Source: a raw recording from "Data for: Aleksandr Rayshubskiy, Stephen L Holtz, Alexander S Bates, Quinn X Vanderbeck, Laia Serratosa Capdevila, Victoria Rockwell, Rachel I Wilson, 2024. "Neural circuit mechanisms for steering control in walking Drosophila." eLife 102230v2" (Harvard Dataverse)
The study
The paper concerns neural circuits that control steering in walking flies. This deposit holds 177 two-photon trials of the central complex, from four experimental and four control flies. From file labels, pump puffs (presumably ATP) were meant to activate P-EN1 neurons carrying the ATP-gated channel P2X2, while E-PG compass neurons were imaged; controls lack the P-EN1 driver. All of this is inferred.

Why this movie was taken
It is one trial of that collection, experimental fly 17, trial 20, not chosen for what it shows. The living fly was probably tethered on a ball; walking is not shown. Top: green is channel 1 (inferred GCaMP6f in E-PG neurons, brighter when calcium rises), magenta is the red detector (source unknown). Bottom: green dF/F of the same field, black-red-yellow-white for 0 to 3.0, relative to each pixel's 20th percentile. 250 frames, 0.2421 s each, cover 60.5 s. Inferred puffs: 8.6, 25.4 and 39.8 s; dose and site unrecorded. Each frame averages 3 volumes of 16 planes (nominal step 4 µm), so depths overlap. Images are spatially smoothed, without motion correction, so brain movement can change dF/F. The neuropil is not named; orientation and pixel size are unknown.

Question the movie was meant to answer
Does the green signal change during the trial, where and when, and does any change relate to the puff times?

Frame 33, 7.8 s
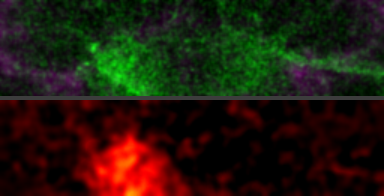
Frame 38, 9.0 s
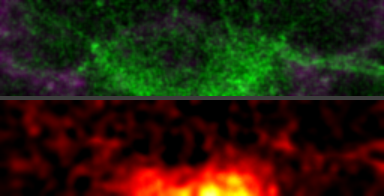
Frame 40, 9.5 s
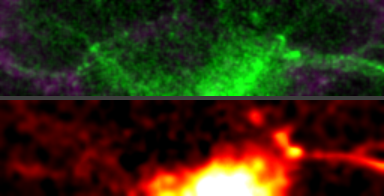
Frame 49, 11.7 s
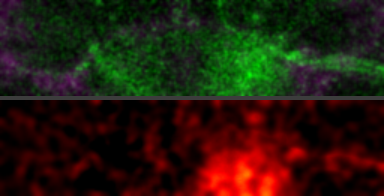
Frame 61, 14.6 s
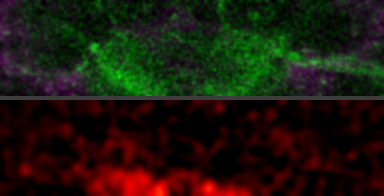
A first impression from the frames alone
The strongest opposite-half bumps occur only in the last second before each puff, forming one stereotyped sequence. Seen: before each surge, weak cropped-edge activity (about 7.3, 24.3 and 38.4 s) gives way to a compact opposite-half bump of dF/F about 2 (8.5, 24.8 and 39.6 s), followed by an off-scale strand-side surge (9.0, 25.8 and 40.3 s). Opposite-half bumps elsewhere in the trial (1.0, 16.5-18.2, 43.3, 46.0 s) reach only about 1 to 1.4. Three repeats of the same lead-in are hard to attribute to chance. Inference, three readings: puffs were triggered by bump position or by behaviour; the true stimulus starts about a second earlier than inferred and the E-PG response has two phases, first the opposite half and then the strand side; or the fly made a similar turn before each puff. The second reading would change the meaning of the whole trial, because the bump would be part of the response and not its starting state.

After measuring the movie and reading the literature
Puffs probably timed by hand to compass signal
Before all three drug puffs in this fly the compass activity sat on one side of the ring and afterwards it was on the other, probably because the experimenters, by their own account, timed puffs by hand to get large jumps; the same held for nine puffs in a second fly but not for a third.

What cannot be tested comes first: there is no record of why each puff was given, no walking data and no second trial of fly 17. The cause below is therefore inferred; the sequence is seen.

E-PG neurons carry a bump of activity round the ellipsoid body that stands for heading, and stimulating P-EN1 neurons makes it jump. Before 3 of 3 puffs in this trial the half opposite the strand peaked at 1.17-1.39, against 0.95 at its largest elsewhere. It passed 0.5 some 0.85-1.06 s before the puff, and the strand-side surge followed 0.15-0.36 s after. Only the true alignment, within a few frames, places such a bump before all three. Starting maps match (r 0.93), as do landing maps (0.97).

Frames average depths, smooth pixels and lack motion correction. Simulated 1-3 pixel shifts alter the signal by under 2%, the ranking survives other boxes and raw green, and red rises no more than green bleed-through predicts. Axial movement cannot be fully excluded, but would not produce these alternating sides.

The source paper offers a ready explanation: the bump 'tended to jump to the same location in every trial', and puffs were 'manually timed' to maximise the jump. In flies 17 and 23, all 12 puffs began with the bump away from the landing map, and all 12 jumps exceeded the 80th percentile of puff-free times. The starting side differs between them. The two controls show no consistent start or landing place.

Several measurements go against a general rule. In fly 22, 3 of 5 puffs came with the bump already at the landing site (r 0.77-0.93), leaving almost no jump. Avoidance of the landing site is not beyond chance in fly 23 (percentiles 0.02-0.60), and two of its similarity tests fail with random times (p=0.08 and 0.17). The large pre-puff size repeats in only 1 of 14 other experimental puffs. I therefore limit the claim to this trial, with support from fly 23, at about 0.8.

An earlier stimulus with a two-phase response is unlikely: in fly 23 the bump held its place about five seconds before one puff, and fly 22 responds without an early phase. Within fly 17 alone it is not excluded. A habitual heading or a repeated turn remains a fair rival.

The nearest paper opened is the source itself, PMC12279373. What is left as new is small: per-puff starting position and size in a few trials. E-PG amplitude is known to vary with turning speed (PMC5440168), which may explain the size here. In trials like this one, pre-puff bump position should not be treated as a random baseline.

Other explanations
1. Fly made a similar turn or held a preferred heading before each puff, timing independent of it: about 0.12. For: fly 22 shows timing was not always selective; a preferred heading would also repeat the starting place in fly 23. Against: within fly 17 only the true alignment fits. A turn and hand timing can both be true.
2. True stimulus about 1 s earlier, two-phase response: about 0.05. For: the lead in fly 17 is near-constant (0.85-1.06 s). Against: in fly 23 trial 15 the bump had held the pre-puff site for about 5 s before the 16.2 s puff (leads there 0.93-5.06 s); fly 22 responds at 0.04-0.22 s with no early phase; over 17 puffs the rise comes 0.04-0.61 s after the logged pulse, matching the paper's jump within 0.5 s. These come from other flies; inside fly 17 alone it is not excluded.
3. Automatic closed-loop trigger: about 0.02; the paper says manual.
4. Movement, bleed-through or display: about 0.01.

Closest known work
PMC12279373 (opened): nearest. Same experiment; states the manual timing and the fixed landing place. Left over: pre-puff position and size measured per puff, and that fly 22 trial 18 departs from it.
PMC5440168 (opened, matched passages only): E-PG bump amplitude varies with angular velocity; no puff timing.
Green et al. 2019, cited by the source for the procedure: two aimed searches did not return it; not read.
PMC10881393, PMC10881397 (openings only): heading bump and steering, not puff timing.

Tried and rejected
Lateral brain shift (simulated); repeated frames and pre-puff saturation; red-channel change beyond green-predicted bleed-through (none); choice of box (ranking unchanged); chance alignment. Withdrawn: my earlier suggestion that fly 22's bump started out of the field, since in 3 of 5 puffs it was already at the landing site. Bright-dot tracking was too noisy (sd 1.1 px). The post-puff hotspot is poorly defined in controls, so hotspot measures there are not relied on. Not runnable: raw pump or dye trace, ball velocity, other fly 17 trials, puff-free trials (all five other-movie openings were used).

